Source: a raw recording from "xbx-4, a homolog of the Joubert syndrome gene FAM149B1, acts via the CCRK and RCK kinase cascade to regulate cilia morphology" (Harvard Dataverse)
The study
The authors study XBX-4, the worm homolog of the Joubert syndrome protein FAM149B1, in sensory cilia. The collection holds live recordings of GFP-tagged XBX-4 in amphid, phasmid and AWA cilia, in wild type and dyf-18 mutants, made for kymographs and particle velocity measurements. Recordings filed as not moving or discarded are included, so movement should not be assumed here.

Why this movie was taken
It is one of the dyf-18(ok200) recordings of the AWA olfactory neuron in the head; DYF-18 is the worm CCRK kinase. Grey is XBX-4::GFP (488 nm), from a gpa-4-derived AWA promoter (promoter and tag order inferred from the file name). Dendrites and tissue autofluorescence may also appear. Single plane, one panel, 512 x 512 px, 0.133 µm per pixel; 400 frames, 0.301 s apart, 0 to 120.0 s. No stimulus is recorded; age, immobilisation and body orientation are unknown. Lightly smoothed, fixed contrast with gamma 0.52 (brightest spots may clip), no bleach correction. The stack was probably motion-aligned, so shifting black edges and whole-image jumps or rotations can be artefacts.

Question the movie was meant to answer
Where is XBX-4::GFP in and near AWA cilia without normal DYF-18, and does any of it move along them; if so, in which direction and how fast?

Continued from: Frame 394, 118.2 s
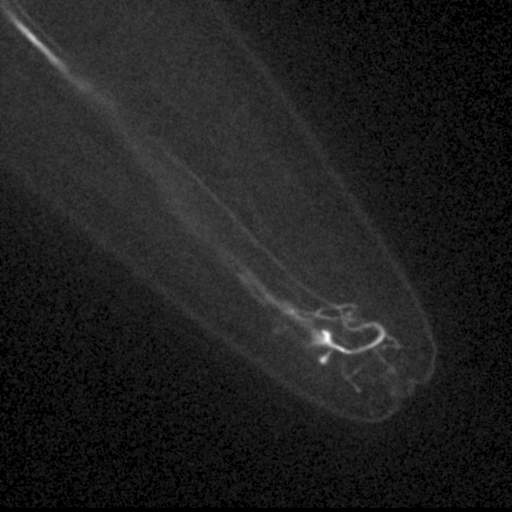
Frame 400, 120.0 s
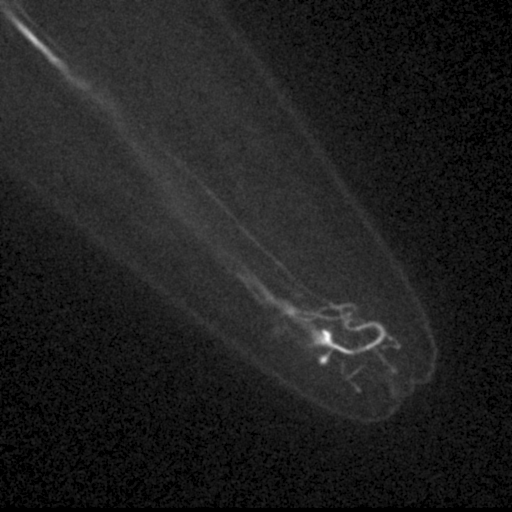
The AWA cilium ends the recording with its form unchanged, after two minutes in which XBX-4 moved mostly outward along it. In these last 1.8 s trains are only weakly visible, at about 0.65 µm/s before the outer bend and 1.2 µm/s in the folded strand, as in earlier stretches. Toward the nose, the side piece and the filament from the outer bend sharpen, while the longer segment's stretch nearest the trunk fades; the last part of the second dendrite and the faint spots behind the base dim. These reverse much of the previous interval's changes, so existing branches probably tilted through the focal plane again.

Compared with the start, signal is lower by about 15 to 20% in the basal pool and trunk and about 30% in the far folded strand, while head tissue lost about 10%. Bleaching and focus drift probably explain much of this. Without normal DYF-18, XBX-4 therefore both enters the cilium and is carried outward on what are probably IFT trains; return traffic is much less visible, and the effect of the mutation on transport still needs a wild-type comparison.

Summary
The AWA neuron extends a dendrite to the nose, where its cilium branches into filaments that display odorant receptors. In *C. elegans* cilia generally, IFT carries cargo out on kinesin-2 and back on dynein; DYF-18/CCRK acts through DYF-5 to restrain cilium length and shape AWA cilia (PMC9391949).

In this mutant, XBX-4::GFP fills a bright, probable ciliary base and a curved trunk about 14 µm long, plus a stalked spot and fainter branches. The trunk does not end at its fold: moving XBX-4 shows that it doubles back beside the trunk, past a bright spot on the dendrite, to about 30 µm from the base. This form persists to 120.0 s without extension or retraction.

Trains of XBX-4::GFP leave the base throughout, although they are masked or faint around 65–68 s and after 114 s. Abrupt brightness changes at 64.7–65.0 s and 114.0 s reverse within seconds and are focus changes. Signal falls slowly, by about 15–20% in the base and trunk, partly from bleaching or drift.

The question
The movie answers it largely. XBX-4::GFP is strongest in the probable base and present along the whole trunk, its folded end, finer branches and dendrite. It moves, mostly outward: about 0.4 µm/s over the first 4–5 µm, 0.55–0.6 µm/s to about 8.5 µm, and 1.05–1.3 µm/s beyond, with a bright train about every 3–5 s. One train runs from about 14 µm at 21.4 s to the dendritic spot at about 32 s. These speeds fit anterograde IFT; the acceleration resembles the kinesin-II to OSM-3 handover described in phasmid cilia (PMC11043347), but no motor or IFT marker is imaged here. Return movement is rarely resolved: one probable packet runs back about 8 µm at about 1.7 µm/s between 82 and 86.5 s.

Normal DYF-18 is therefore not required for XBX-4 to enter the cilium or be transported outward. Another *dyf-18* recording of this collection shows a similar long, hairpin-shaped cilium with outward trains, whereas a wild-type one shows a stalk of about 6 µm splitting into many branches. Its short, mobile stalk did not give reliable speeds, so any effect of the mutation on transport rate stays open.

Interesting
1. A bright spot on a short stalk persists about 3 µm from the base. It could be a swollen side branch storing XBX-4, or an overlapping process. I am moderately confident that it is stalked, but not of its identity. Z-stacks with membrane and transition-zone markers would distinguish these; photobleaching would test exchange.

2. Outward trains are frequent but visible returns rare, and the cilium does not fill. XBX-4 may return in small or dispersed pieces, by diffusion, or on dim retrograde trains. I am confident of the asymmetry, not of its cause. Imaging XBX-4 with an IFT and a dynein marker, and photobleaching the folded strand, would test it.

3. A thin second dendrite meets the folded strand at 74.9, 89.9 and 118.2 s. It probably belongs to the other AWA neuron and crosses here, because trains in the strand come from the trunk and none is resolved in the thin dendrite. Confidence is moderate; labelling one AWA neuron mosaically in three dimensions would settle it.

4. A faint spot near the trunk's distal offshoot is visible at 0.0, 87.8 and 101.1 s at the same place. It could be a fixed side branch or a stationary XBX-4 accumulation; co-imaging a membrane marker would help.

